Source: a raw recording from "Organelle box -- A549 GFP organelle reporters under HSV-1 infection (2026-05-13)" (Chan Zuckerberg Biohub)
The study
Live A549 human lung adenocarcinoma cells, each well carrying one GFP-tagged organelle marker, are left uninfected or given mCherry-tagged herpes simplex virus 1 (HSV-1) at MOI 3 and imaged every 3 h on a spinning-disk confocal. The collection pairs organelle reporters with label-free phase, virus and DNA signals.

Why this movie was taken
It is one of 16 fields of infected well B3 with this marker; uninfected controls are in well A3. It was not chosen for what it shows and may be uneventful. Four panels of one field: top left, GFP-LAMP1 (lysosomes), a maximum projection that may not span the whole cell depth; top right, phase, one plane; bottom left, viral mCherry, which fills infected cells, one plane; bottom right, Hoechst (DNA), one plane. 0.352 µm per pixel. Eight frames, 0 to 21 h after virus was added; cells can move, divide or detach unseen between frames. Fluorescence is shown with gamma 0.7 and fixed contrast; the brightest parts can saturate. No bleaching, drift or focus correction.

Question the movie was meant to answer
Do the LAMP1 signal, cell shape, nuclei and viral mCherry change over 21 h after virus addition, and if so, when and in which cells?

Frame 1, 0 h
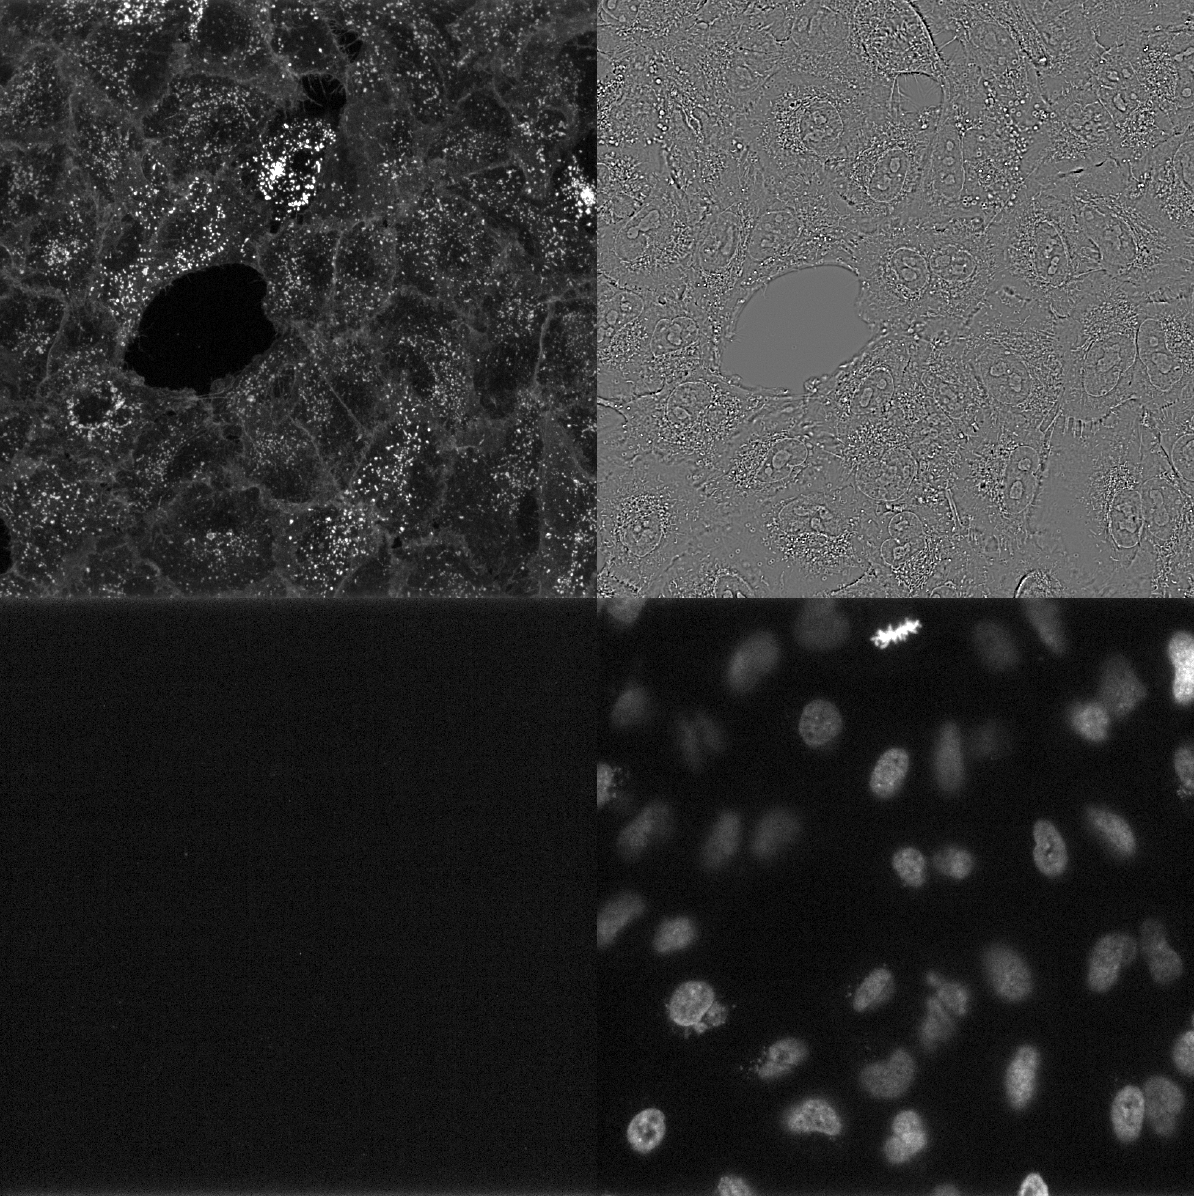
These A549 cells, a lung epithelial cancer line, form a nearly confluent sheet whose lysosomes carry GFP-LAMP1, a heavily glycosylated protein of the lysosomal limiting membrane. New LAMP1 leaves the Golgi and reaches lysosomes directly or by way of the plasma membrane and endosomes, while motors on microtubules set where lysosomes sit. HSV-1 enters by membrane fusion, sends its capsid along microtubules to the nucleus, and transcribes and replicates its DNA there. The experiment asks whether, as infection takes over the cell, lysosomes, cell shape and nuclei change alongside viral mCherry.

At 0 h the sheet looks healthy and shows no viral expression: mCherry is at background, as expected before newly made viral protein could accumulate. LAMP1 marks scattered and perinuclear puncta, plus faint cell outlines that probably reflect reporter at the surface. Its level varies; one cell near the large cell-free gap is packed with bright puncta around an ordinary interphase nucleus, so this brightness precedes viral expression. Phase shows flat, spread cells with clear nucleoli, and one cell holds a condensed metaphase plate, so the culture is still cycling. Hoechst specks beside a few nuclei could be micronuclei, engulfed DNA or dye in lysosomes; they too predate any visible infection.

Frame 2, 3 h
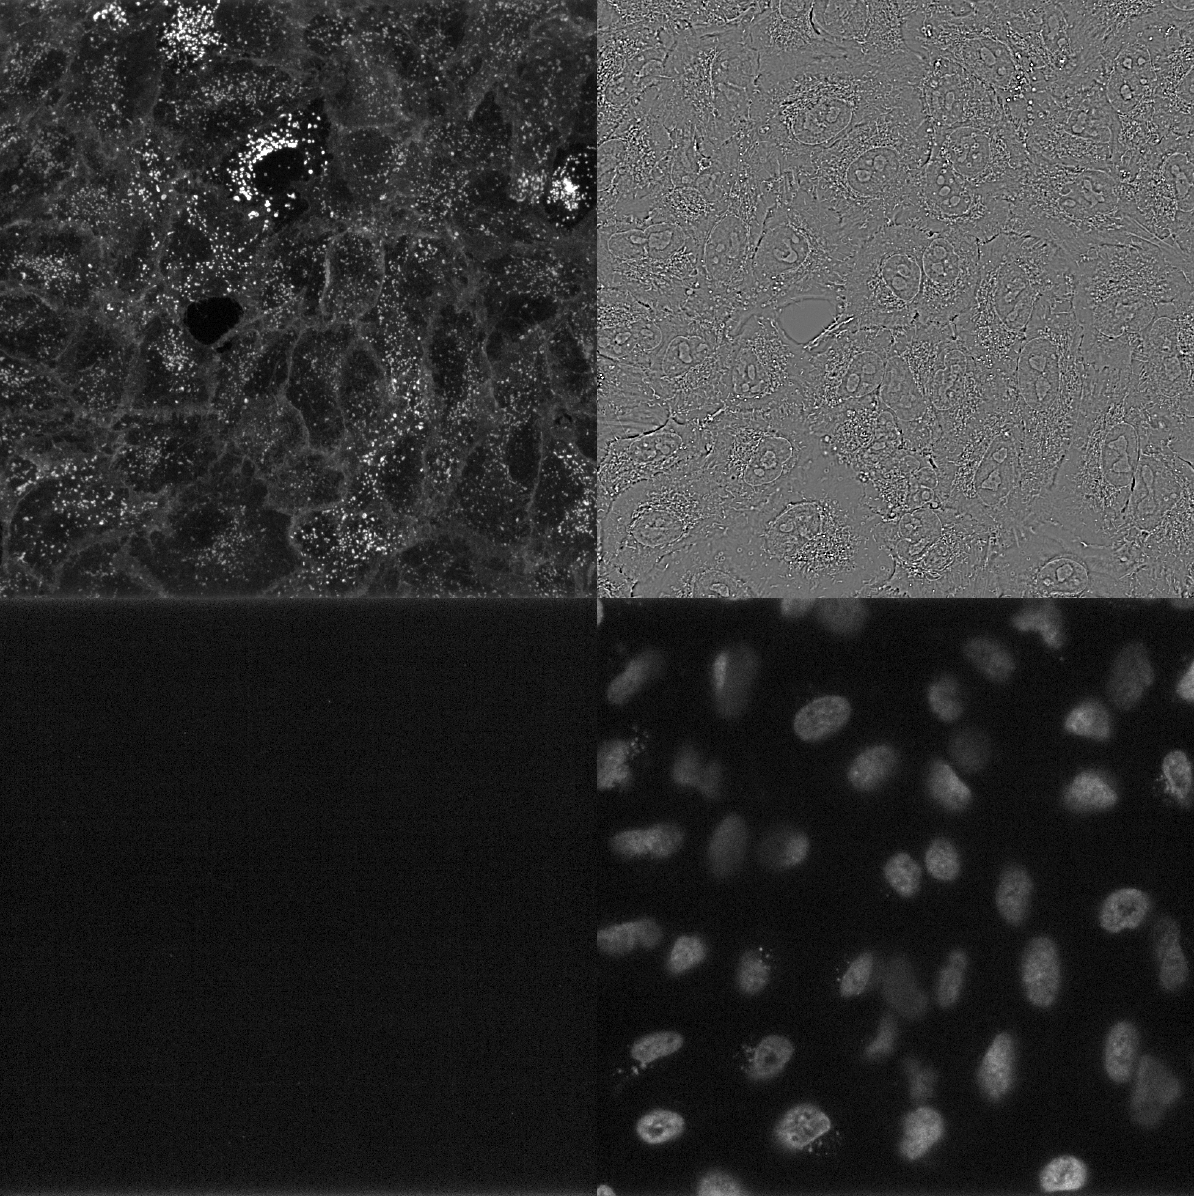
The sheet is still behaving like uninfected epithelium, and its main activity is closing its gap. Bordering cells have spread or crawled inward so that the large hole has shrunk to roughly a third of its width, which requires working actin and adhesion. The metaphase plate is gone and no condensed chromosomes remain. That cell probably finished dividing between frames, though its daughters can't be picked out.

Viral mCherry stays at background. Virus may already have entered and begun early transcription, since HSV-1 early genes are typically on by 3 h, but this reporter does not yet show it. Nuclei keep their interphase texture and nucleoli.

LAMP1 puncta remain scattered and perinuclear in most cells. In the lysosome-rich cell they now form a crescent on one side of the nucleus, probably ordinary microtubule-based repositioning. Hoechst specks now lie in the cytoplasm beside several more nuclei, which favours dye or DNA in endolysosomes over micronuclei, but doesn't prove it.

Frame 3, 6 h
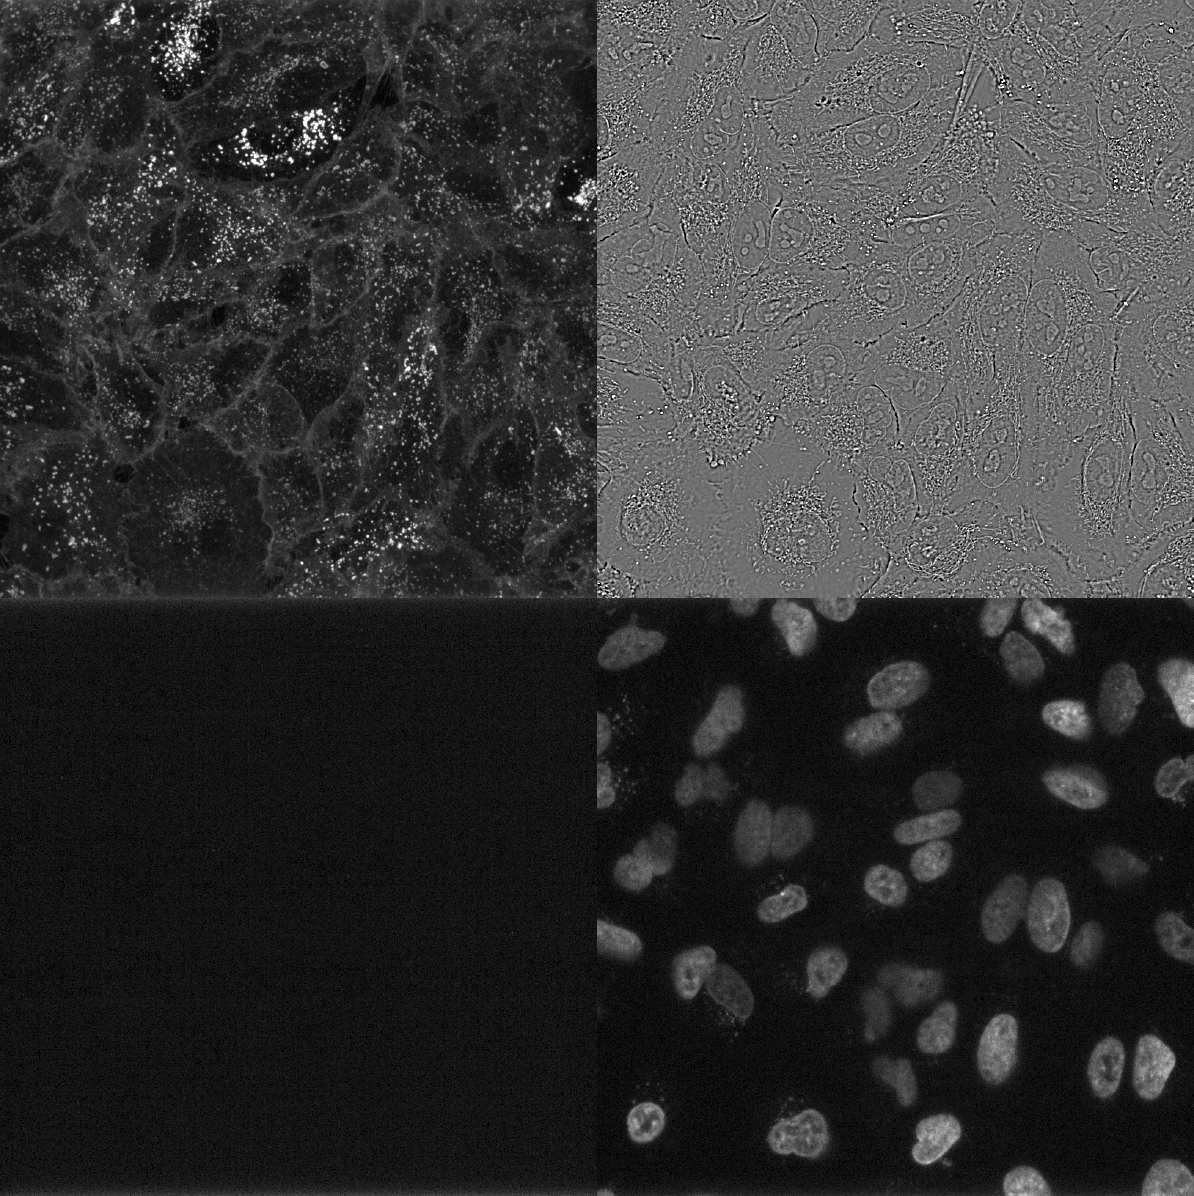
The sheet has finished closing its gap and is still crawling and rearranging: no opening remains where the hole was, nuclei have shifted relative to their neighbours, and one cell near the lower edge is spread into a broad, thin lamella around its lobed nucleus. These cells therefore keep working actin and adhesion, with no widespread rounding. Uninfected wells close their gaps over the same hours, so this is ordinary behaviour for A549 cells.

Viral mCherry is still at background, so infection remains unproven here. Early viral transcription could be under way unseen, or mCherry may be too dim to detect. Most nuclei keep interphase texture and nucleoli. One lobed nucleus at the right edge has a brighter rim, but its interior is still filled and uninfected wells hold similar nuclei, so it isn't the emptied, marginated nucleus of later HSV-1 infection. Crisper Hoechst overall probably reflects focus or dye uptake.

The lysosome-rich cell has elongated, and its lysosomes have regrouped from a crescent into clusters along and beside the nucleus. Its surrounding cytoplasm is darker than its neighbours', so its LAMP1 is concentrated in lysosomes, with little diffuse or surface reporter. Other cells keep scattered puncta and faint outlines. Across the sheet the diffuse LAMP1 has dimmed by about an eighth, but uninfected wells dim at least about as much, so this is not yet a response to virus.

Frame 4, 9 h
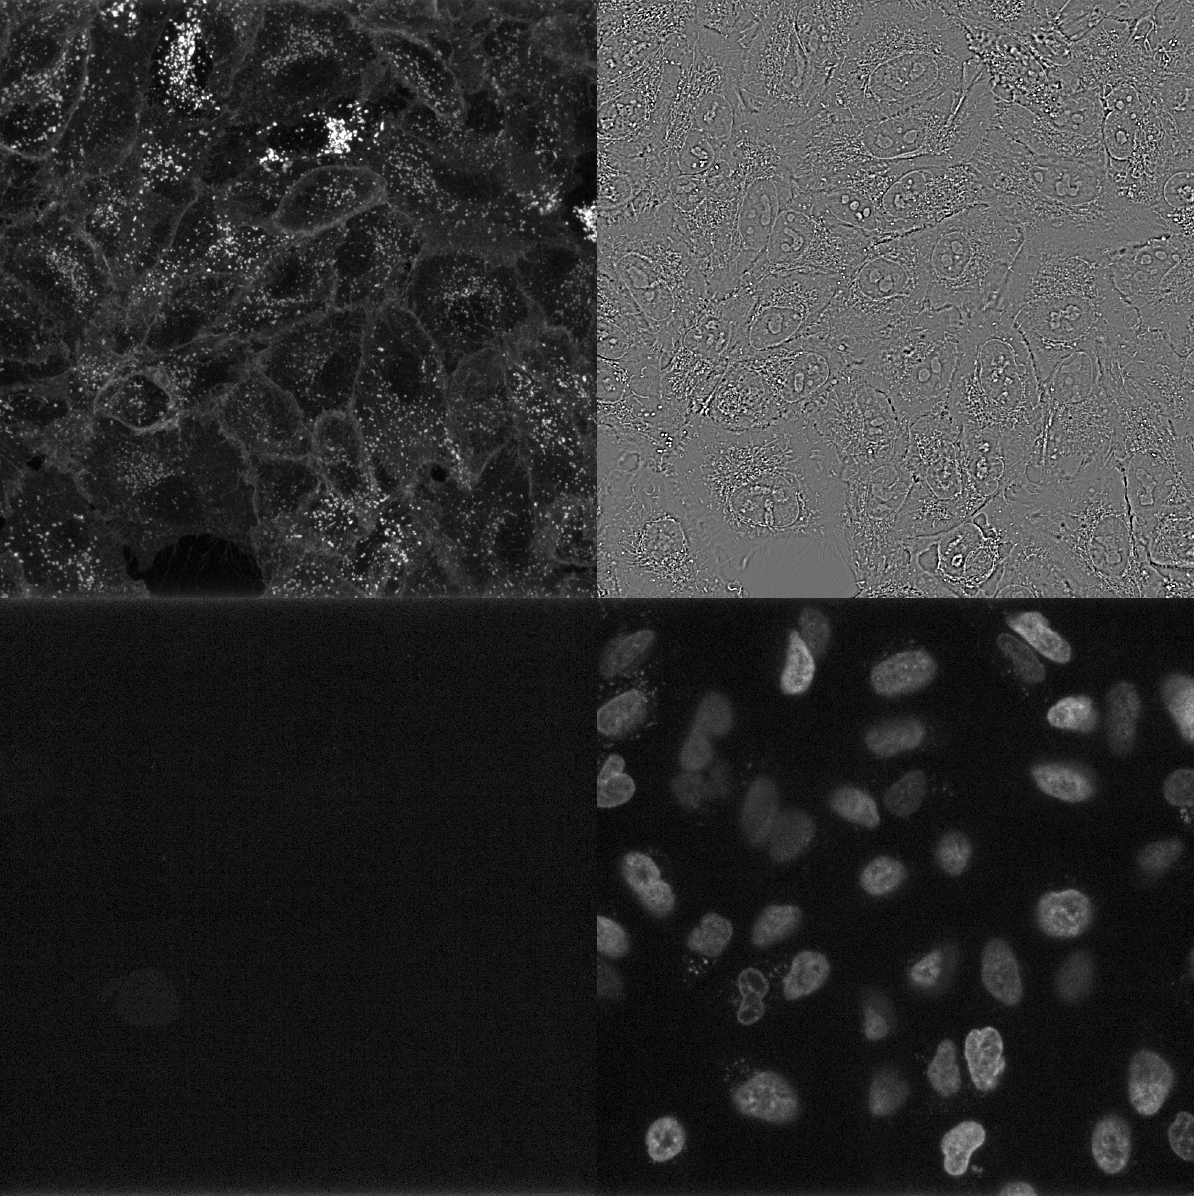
Infection shows itself here for the first time. One cell, above and beside the broad lamella cell, now carries faint mCherry, and its nucleus is small, two-lobed and hollow, with host chromatin pressed into a thin rim. In HSV-1 infection, growing viral replication compartments push chromatin outward this way [PMC6832731], and the two signs coinciding favours infection over early apoptosis alone. The same cell has contracted, and LAMP1 outlines it as a bright ring, probably because membrane is heaped up at its retracting edge; more surface LAMP1 is possible too. A second cell at the left edge is probably starting as well: mCherry there is only just above the faint patches seen in uninfected wells, but it overlies another lobed nucleus with a bright rim.

Several other cells have rounder, sharper LAMP1 outlines without mCherry, so these could be early infection or ordinary shape change. Most nuclei keep interphase texture, so infection is either asynchronous or still largely below detection.

The broad cell has moved away from the lower edge, leaving a new gap crossed by thin retraction fibres. The lysosome-rich cell, still mCherry-negative, has gathered its lysosomes into tight clumps near both ends of its nucleus.

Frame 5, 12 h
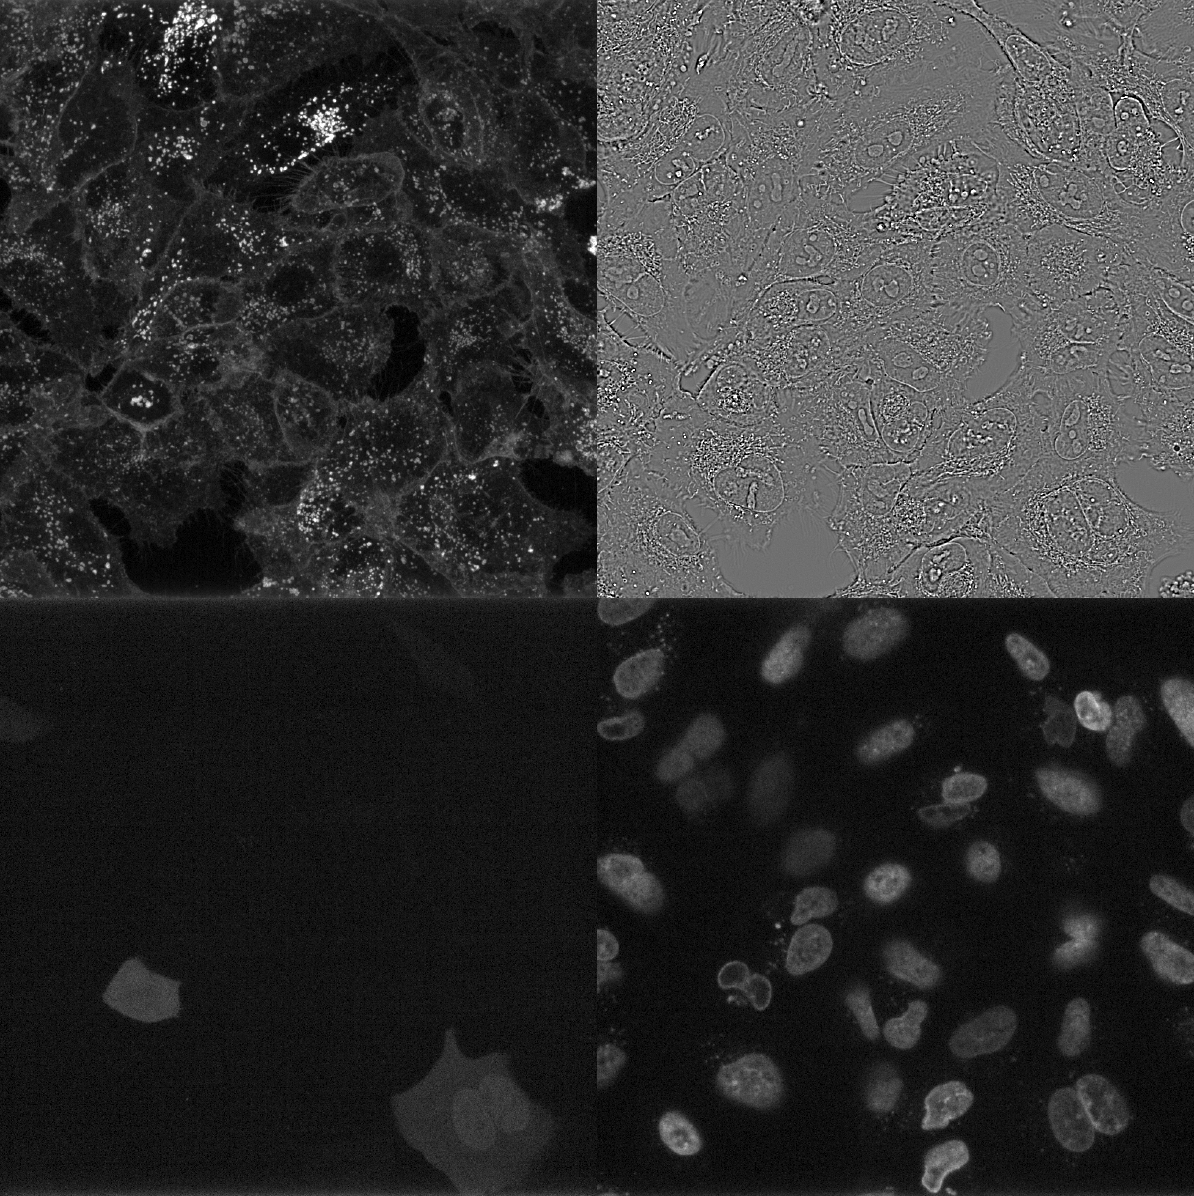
Infection is now advancing cell by cell. In the first infected cell, mCherry has risen about eightfold as viral protein accumulates, and its nuclear lobes have swollen by roughly a fifth in area into clearer hollow shells, consistent with expanding viral replication compartments. Its lysosomes have drawn into a tight LAMP1 cluster by the cleft between the lobes, leaving the cytoplasm nearly empty inside the bright outline. Inward microtubule transport is a likely cause, with contraction helping. A Hoechst speck coincides with this cluster, strengthening the endolysosomal reading of such specks.

A broad cell with two nuclei at the lower right now expresses mCherry, strongest in its nuclei, yet stays spread with scattered lysosomes and little chromatin margination. Viral expression can therefore precede contraction and lysosome clustering. The left-edge signal is now plain and overlies a small hollow nucleus, and a spindle-shaped cell at the upper right is faintly positive, so infection is asynchronous.

The lower gap has widened and others have opened, some beside mCherry-negative cells. Uninfected sheets at this age keep only small gaps and go on spreading, so the retraction goes with the infected well; its mCherry-negative participants may be infected below detection or responding to neighbours. The lysosome-rich cell clusters its lysosomes without mCherry, and similar cells occur in uninfected wells, so clustering isn't specific to infection.

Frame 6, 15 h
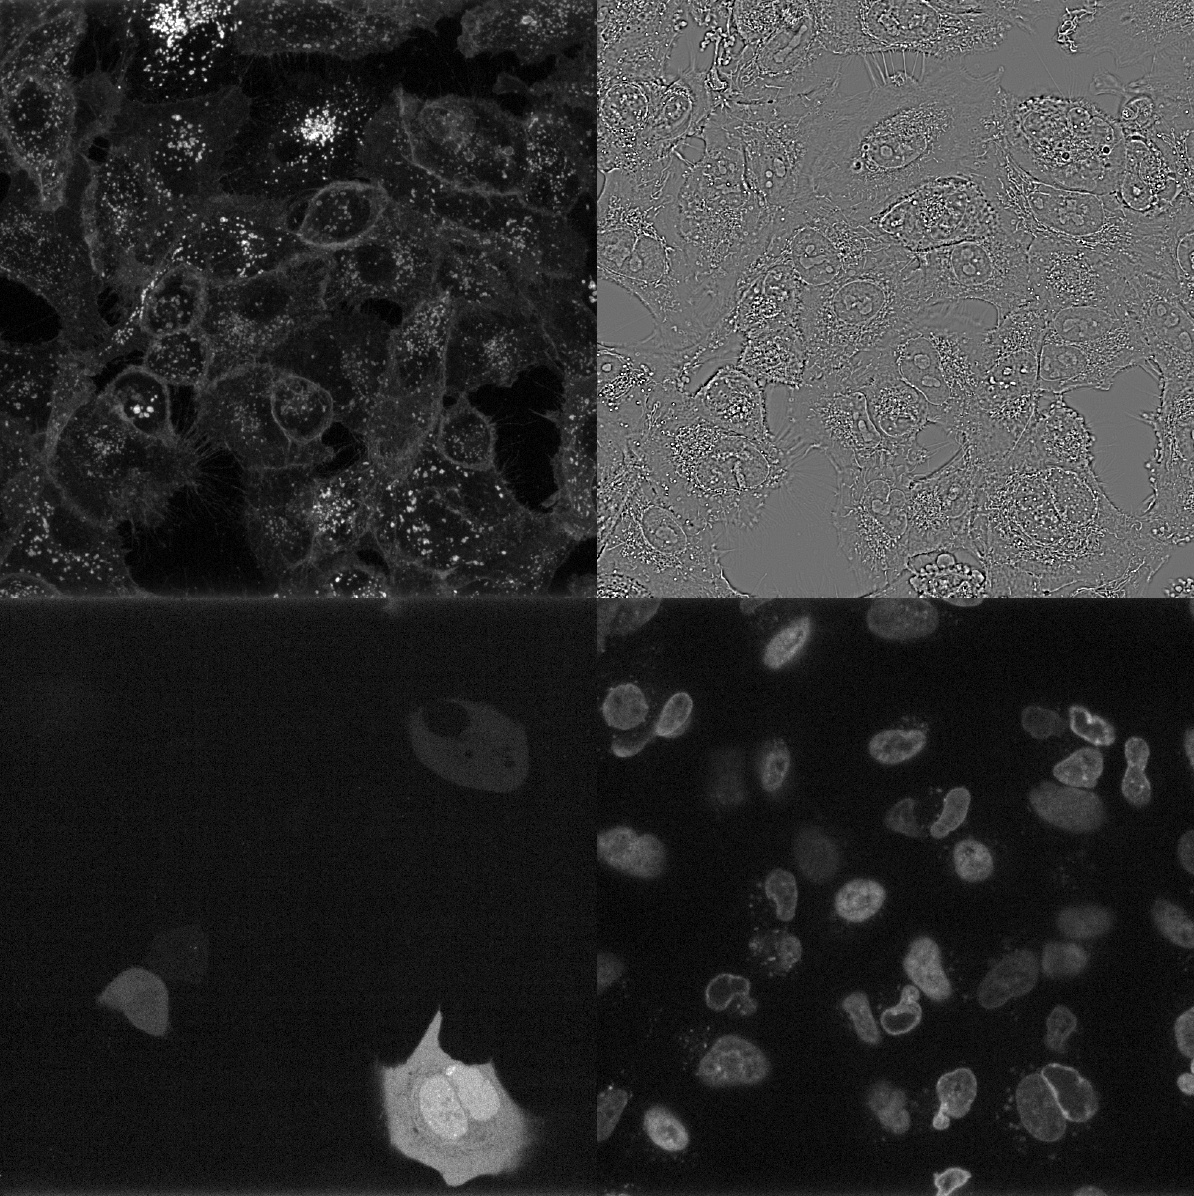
Viral protein output now differs sharply between cells. The binucleate cell's mCherry has surged about sixfold, strongest in its nuclei, and one nucleus has pushed chromatin into a bright rim while its partner keeps more texture, so replication compartments probably mature unevenly even in shared cytoplasm. Its edges have pulled in between pointed attachments, but its lysosomes stay dispersed. The first positive cell has not brightened further, suggesting its output has levelled off; its nucleus remains hollow, with lysosomes clustered beside it.

A rounded neighbour touching that cell is now faintly positive; spread or independent, slower infection could explain this. The faint upper-right spindle has been replaced by a broader, vacuolated, LAMP1-outlined oval whose mCherry area overlies at least two nuclei, one rimmed. The spindle cell may have crawled and spread there, or cells may have joined. The left-edge mCherry is dimmer and blurred but broader, over rimmed and crescent nuclei, so that cell has probably moved out of the focal plane rather than stopped expressing.

Several mCherry-negative cells have rimmed nuclei, one inside a tight LAMP1 ring, so mCherry probably misses some infected cells. Another blebs at the lower edge, perhaps dying. Gaps now take up about a tenth of the field, twice the uninfected level. Diffuse LAMP1 within cells has fallen by about 40% since 0 h and is still falling, whereas in uninfected wells it has levelled off. The lysosome-rich cell stays flat and mCherry-negative.

